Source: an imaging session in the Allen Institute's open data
# Fast motion quiets a column of visual cortex but still drives many cells in a thin band

The neurons in this patch of mouse primary visual cortex were more active in front of an empty grey screen than in front of strong, fast-moving stripes. When the stripes drifted quickly, the population's firing fell by more than half, and it sprang back within a fifth of a second of their disappearance. The cells that kept responding were most common in a thin band. At 243 µm below the surface, 31% of neurons were driven by fast motion. Only 41 µm deeper, 5% were, although the two depths answered slow motion almost equally well.

The quieted cortex still signalled the direction of motion almost without error. In this circuit, a stimulus changed which cells fired far more dependably than it raised total firing.

## The circuit and the experiment

Primary visual cortex receives the eye's signals through the thalamus, mainly in layer 4, and passes them to layers 2 and 3 above and layer 5 below. Most of its neurons are excitatory, and many prefer one orientation or direction of motion. A minority are inhibitory and limit how much the rest can fire.

This four-month-old male mouse expressed a fast calcium indicator, jGCaMP8s, targeted to the cell bodies of both kinds of neuron. The two kinds cannot be told apart here. Eight planes, from 39 to 324 µm deep, were imaged together about 9.5 times a second in a column 400 µm wide. They held 2,929 neurons after likely duplicates were set aside.

The mouse belongs to a study of learning, but in this hour it only watched. Striped gratings drifted in one of eight directions for two seconds, followed by one second of grey. Two blocks varied contrast from 5% to 80% at a drift rate of 1 Hz. They alternated with two blocks that varied drift rate from 1 to 15 Hz at 80% contrast. Stripe width never changed, so speed and flicker rate rose together. Besides 1,091 gratings there were 29 blank trials on which the screen stayed grey, and six minutes of grey divided the session. The mouse ran about 8% of the time.

Below, "slow" means 1 Hz (25 degrees per second) and "fast" means 8 or 15 Hz (200 or 375 degrees per second), both at 80% contrast unless stated. "Firing" is inferred from calcium and given relative to blank trials. ΔF/F is a cell's fractional change in brightness. All measurements come from this one session.

## 1. Fast gratings suppress half of all neurons

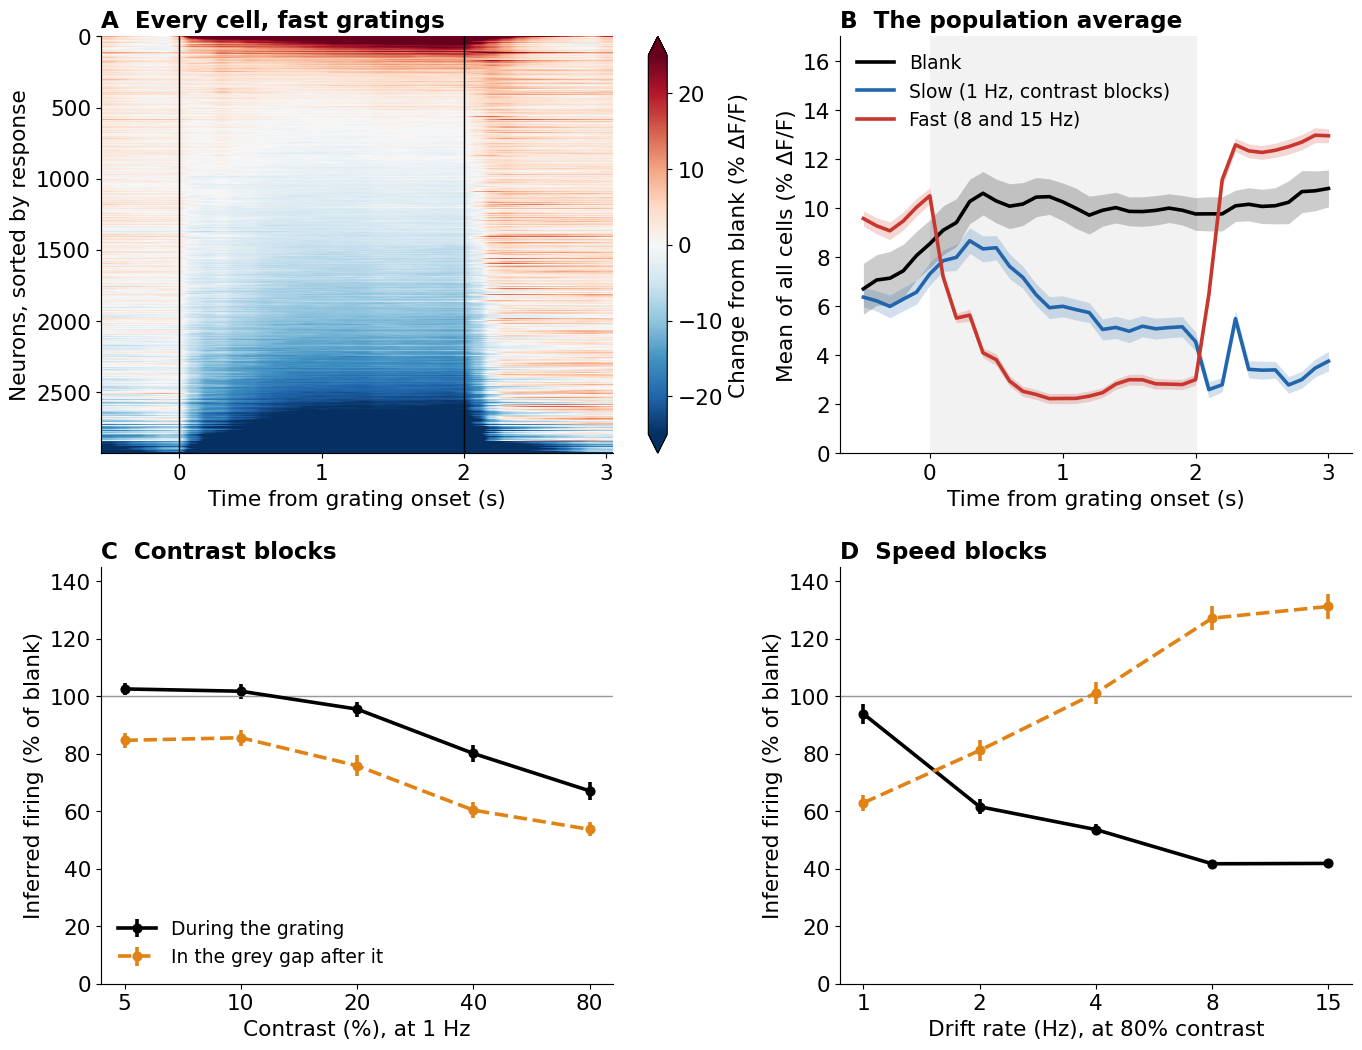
Faint gratings left total firing unchanged, at 103% of the blank level for 5% contrast. Firing fell to 80% at 40% contrast and to 67% at 80% contrast (panel C). Speed had a larger effect. Within the speed blocks, firing went from 94% of blank at 1 Hz to 62% at 2 Hz, 54% at 4 Hz and 42% at both 8 and 15 Hz (panel D). Section 4 returns to the slow grating's two different values.

Averaged over directions, fast gratings significantly suppressed 52% of neurons and excited 13% (panel A). In 46% of all neurons the suppression was significant and none of the eight directions lifted activity above blank. The suppressed cells completed half of their fall in about 0.14 seconds. They were not simply cells that ignore gratings: a third of the neurons driven by slow gratings were suppressed by fast ones.

The fall was present in the uncorrected fluorescence, and it was about twice as large in cell bodies as in the surrounding tissue. It was too quick for a change in blood flow, and it recurred in both speed blocks (43% and 40% of blank). Its size does depend on the reference. Cells were somewhat more active on brief blanks than during the six minutes of grey. Against that longer rest, fast gratings left 53% of firing and faint gratings raised it to 130%.

A plausible mechanism is that fast thalamic input keeps recruiting inhibitory neurons after it has stopped being an effective drive for most excitatory ones. Inhibition would then remove the ongoing activity that cells have on a grey screen. This is a guess. A withdrawal of steady excitation would look the same in calcium.

## 2. Responses to fast motion change sixfold across 41 µm

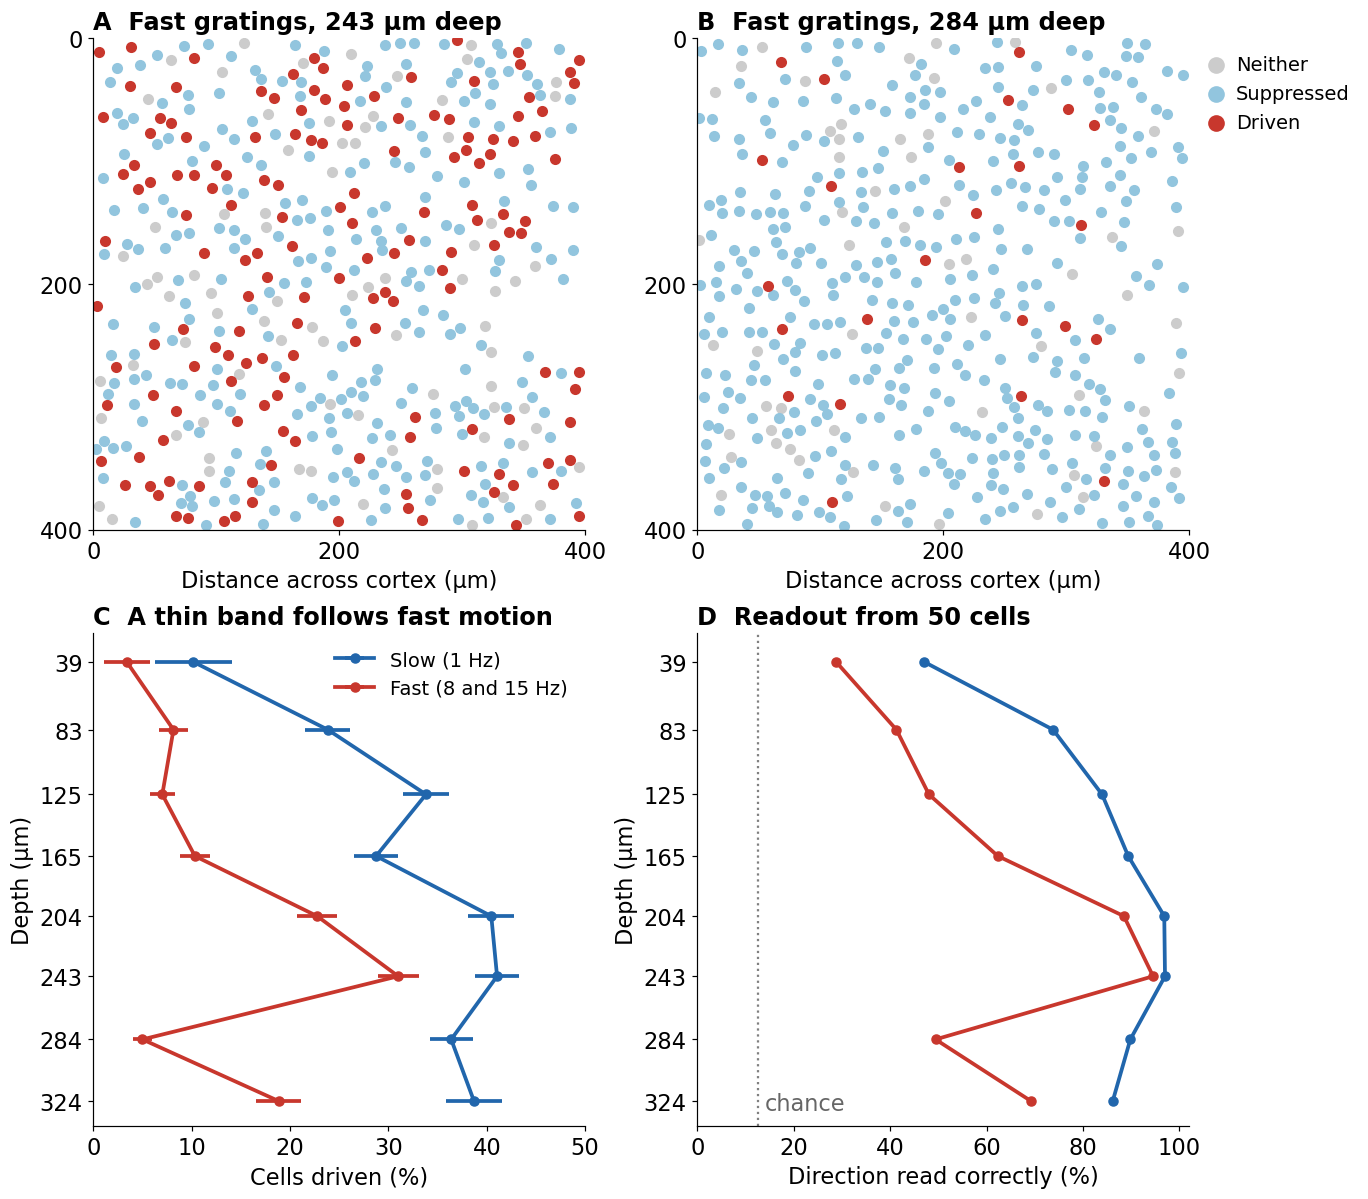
A cell counts here as driven if its best direction in either half of the session reliably raised its signal by more than 10% ΔF/F in the other half. Slow gratings drove 35% of neurons and fast gratings drove 15%, or 433 cells. With trials shuffled, fewer than 30 cells met the standard for fast gratings.

Fast gratings drove 7–10% of neurons between 83 and 165 µm, 23% at 204 µm and 31% at 243 µm. These last two planes held a third of the neurons but 58% of the fast-driven cells. The share then collapsed to 5% at 284 µm and partly recovered to 19% at 324 µm (panel C). The 284 µm plane was the most active on grey and the most suppressed in the column: 84% of its cells fell significantly, and its total firing dropped to 19% of blank. The band did not escape suppression. At 243 µm, 55% of cells were suppressed and lay intermingled with the driven ones (panel A). Total firing held at 70% there, as it did at 324 µm.

The step mattered for what each depth could signal. Fifty cells at 243 µm identified the direction of a fast grating on 95% of trials, against 49% for fifty cells at 284 µm (panel D). Chance is 12.5%.

Poor imaging of the deeper plane does not explain this. Slow gratings drove 41% and 36% of cells at the two depths, and fifty cells gave their direction with 97% and 90% accuracy. The step appeared in all four quarters of the field, in bright and dim cells, among cells equally active on grey, in uncorrected fluorescence, and with running trials excluded.

The band's cells were mostly broad in their taste for speed. Seven in ten of the fast-driven cells at 243 µm also answered slow gratings. What changed with depth was how far a cell's range extended. Among cells driven by slow motion, 53% also followed fast motion at 243 µm, and only 9% did so at 284 µm.

Cell bodies were smallest in these two planes, just under 13 µm across, and grew to about 15 µm at 324 µm. That suggests the step lies within layer 4 or at its upper border, although the recorded depths are shallow for that layer and no histology confirms it. One guess is that thalamic axons carrying fast signals end preferentially in the upper tier. Another is that the lower tier receives stronger inhibition. Either way, pooling these two depths would hide the sharpest division found in this column.

## 3. In the resting mouse, slow gratings set off a 4.4 Hz rhythm

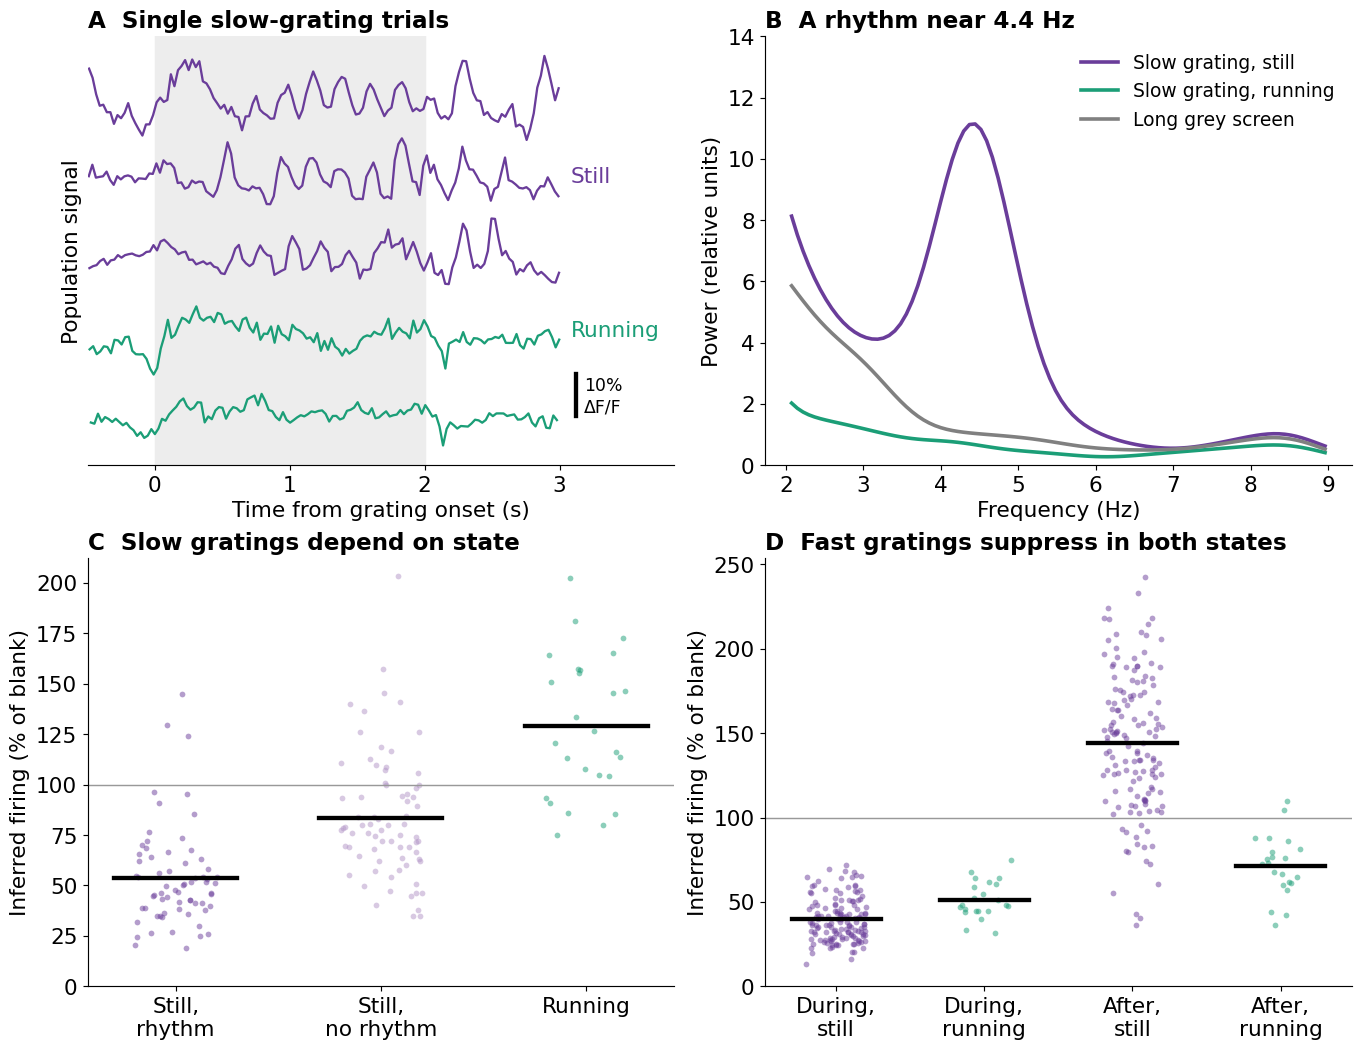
While the mouse sat still, slow gratings often set the whole column pulsing at about 4.4 Hz (selected examples in panel A, the average in panel B). Power near that frequency averaged six times its level on the long grey screen. The rhythm appeared on 67 of 141 still trials, counting those whose power exceeded 95% of grey-screen periods. It appeared on none of 26 running trials. Within the contrast blocks it grew more common with contrast, from 14% of still trials at the lowest to 57% at the highest.

The brain largely set the pace itself. The peak stayed between 4.2 and 5.3 Hz while the drift rate ranged from 1 to 15 Hz, and the pulses were mostly not locked to the stimulus. During the rhythm, 99% of cells tended to rise and fall with the population in another plane. Brain movement, which should brighten some cells and dim others, is an unlikely cause.

The rhythm went with weak responses. Slow gratings left total firing at 54% of blank on still trials with the rhythm and 84% on still trials without it. During running they raised it to 129% (panel C). Driven cells answered their preferred direction with 30%, 40% and 64% ΔF/F in these three conditions. The net suppression by slow gratings was therefore a property of the resting animal, and running reversed it.

Fast gratings behaved differently. They held firing at 40% of blank in the still mouse and 51% in the running mouse (panel D). Grey-screen firing may itself be lower during running (74% on only three blanks), so the suppression is probably milder then. The rhythm also occurred on 30% of still trials with fast gratings, but suppression was deepest on those without it. Slow and fast gratings thus seem to lower activity by at least partly different routes.

Other work has shown that visually evoked 3–5 Hz oscillations reduce the responsiveness of these neurons (Einstein and colleagues, 2017), and that familiar stimuli evoke a 5 Hz rhythm (Gao, Lim and Chubykin, 2021). This is probably the same phenomenon, perhaps produced by the loop between cortex and thalamus. Those reports found it across arousal states, whereas here it was absent on running trials with slow gratings. Pupil size was unavailable, so drowsiness could underlie both the rhythm and the weak responses.

## 4. Fast and slow gratings leave opposite after-effects

The same grey screen found the cortex in opposite conditions depending on what had just ended. After a fast grating, suppressed cells recovered halfway in about 0.16 seconds, and total firing overshot to 129% of blank. After a slow grating, firing stayed low, at 58%. Within the speed blocks, 61% of neurons were more active in the gap after a fast grating than after a slow one, and 7% showed the reverse. Late in the gap, the population revealed which of the two had been shown on 98% of held-out trials, although lingering calcium contributes to that figure.

The overshoot belonged to the resting mouse. Firing after fast gratings reached 144% of blank when the animal was still and 71% when it ran. The suppressed cells returned to about their blank brightness. The clearest overshoot came from quieter cells that the grating had changed little, which rose from about 6% ΔF/F on blanks to 10% in the gap. Neurons in this area are known to rebound when experimentally imposed inhibition ends (Shapiro, Michaud and Crowder, 2025). Release from inhibition, which calcium would barely reveal in a quiet cell, is therefore one explanation, and a thalamic response to the grating's disappearance is another. The low after slow gratings was the same whether or not the rhythm had accompanied them (59% and 57%), and may reflect fatigue of excitatory synapses.

Little of this carried through the next stimulus. By the second half of the next grating, the previous speed had no detectable effect on mean activity. Repeating a direction did not weaken the cells that preferred it. Their response was 14% larger in ΔF/F and about 10% larger in inferred firing, with no such gain two trials later. This was more than afterglow, because the same cells were barely brighter when a different direction followed. Leftover calcium could still make the indicator more sensitive to new spikes, so the firm result is the lack of net adaptation to one two-second exposure.

The wider context may matter more. An identical slow grating left firing at 69% and 65% of blank in the two contrast blocks, but at 97% and 92% in the two speed blocks. The difference persisted in the still mouse. About half of it, measured in ΔF/F, disappeared once shifts in resting fluorescence and slow drift were allowed for. The remainder could reflect gradual adaptation to slow motion, which made up all of the contrast blocks and only a fifth of the speed blocks.

## 5. A faint grating changes which cells fire while the total stays at the blank level

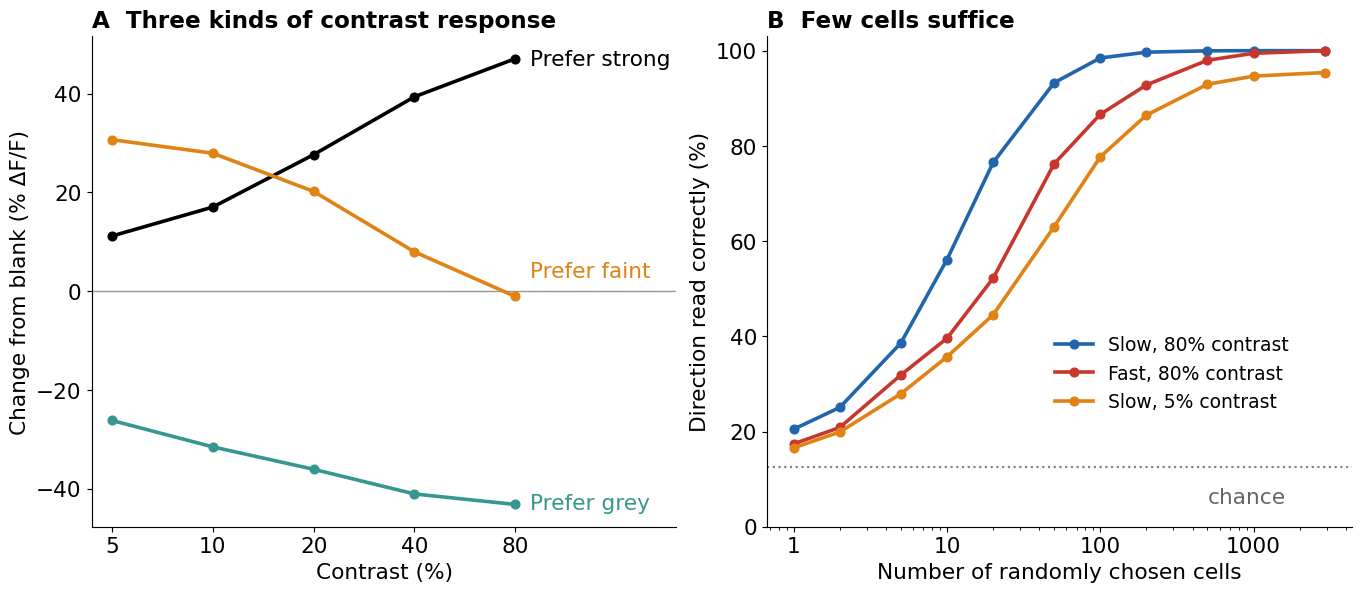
The unchanged total at 5% contrast concealed large changes in single cells (panel A). About 10–12% of neurons behaved conventionally and responded at least twice as much to strong gratings as to faint ones. Nearly as many, 8–10%, did the opposite. On average these cells gave 31% ΔF/F at 5% contrast in their preferred direction and nothing at 80%. Of those identified in one half of the session, 92% still responded more to faint than to strong gratings in the other half, against about half of all cells.

A third group, 3–5% of the population depending on which blanks serve as the reference, preferred grey and was markedly suppressed even by 5% contrast. In the clearest of these cells, the faintest grating already produced about 60% of the suppression caused by the strongest. Their cell bodies dimmed while the surrounding tissue did not, and they occurred at every depth. During the one long grey period their activity started high and sank about halfway toward its suppressed level over the following minutes. They may signal the recent disappearance of pattern as well as its absence.

Millman and colleagues (2020) found that one class of inhibitory neuron, VIP cells, responds to low contrast, mainly during running, while another, somatostatin cells, responds to high contrast. VIP cells inhibit somatostatin cells, so faint stimuli can release excitatory neurons from inhibition that strong stimuli restore. That circuit could produce the faint-preferring cells seen here. That study found such excitatory cells in layers 2 to 4 and hardly any deeper. Here faint-preferring cells made up 5–14% of every plane from 83 to 324 µm, with no steady decline. The grey-preferring cells could be shaped by local inhibition or could inherit their behaviour from the thalamus. This session cannot decide between the two.

## 6. A few dozen cells carry direction, and neighbours share little tuning

Twenty randomly chosen neurons identified the direction of a slow grating on 77% of held-out trials, fifty on 93% and a hundred on 98% (panel B of the last figure). A hundred cells reached 87% for fast gratings and 78% for gratings of 5% contrast. The whole population reached at least 95% in all three cases. Even the suppressed cells, taken together, gave the direction of fast motion on 95% of trials, so suppression left their selectivity partly intact.

The code was also consistent across stimuli. A readout learned from slow, strong gratings was 99% correct on fast gratings and 99% correct on the faintest ones. Although the most active cells changed, enough neurons kept their direction preferences for one downstream listener to use them throughout. The same population carried the animal's state: fifty random cells ranked a running trial above a still one 96% of the time.

Direction preference had almost no map. Driven cells more than 15 µm apart in a plane had tuning correlations of only 0.01–0.04, whatever their separation. Closer pairs reached 0.18, but touching cells can share light. Trial-to-trial fluctuations were weakly shared across the whole field, with correlations declining from 0.08 for near neighbours to 0.06 beyond 300 µm, and about 0.05 between depths more than 100 µm apart. Preference mattered more than distance. Cells preferring the same direction correlated at 0.12, those preferring opposite directions along the same axis at 0.08, and those at right angles at 0.06. This fits the established tendency of similarly tuned neurons in mouse visual cortex to connect with each other while lying scattered among the rest.

## What this column suggests

Across the cortical surface, this circuit mixed its direction preferences almost at random. Through its depth, its sensitivity to speed changed sharply within a few cell diameters. Contrast, speed and the animal's state moved its total output over a roughly threefold range while direction stayed readable. Whether the fast-motion band is a general feature of mouse visual cortex, or particular to this site and animal, needs other mice, finer steps in depth and molecular identification of the cells.

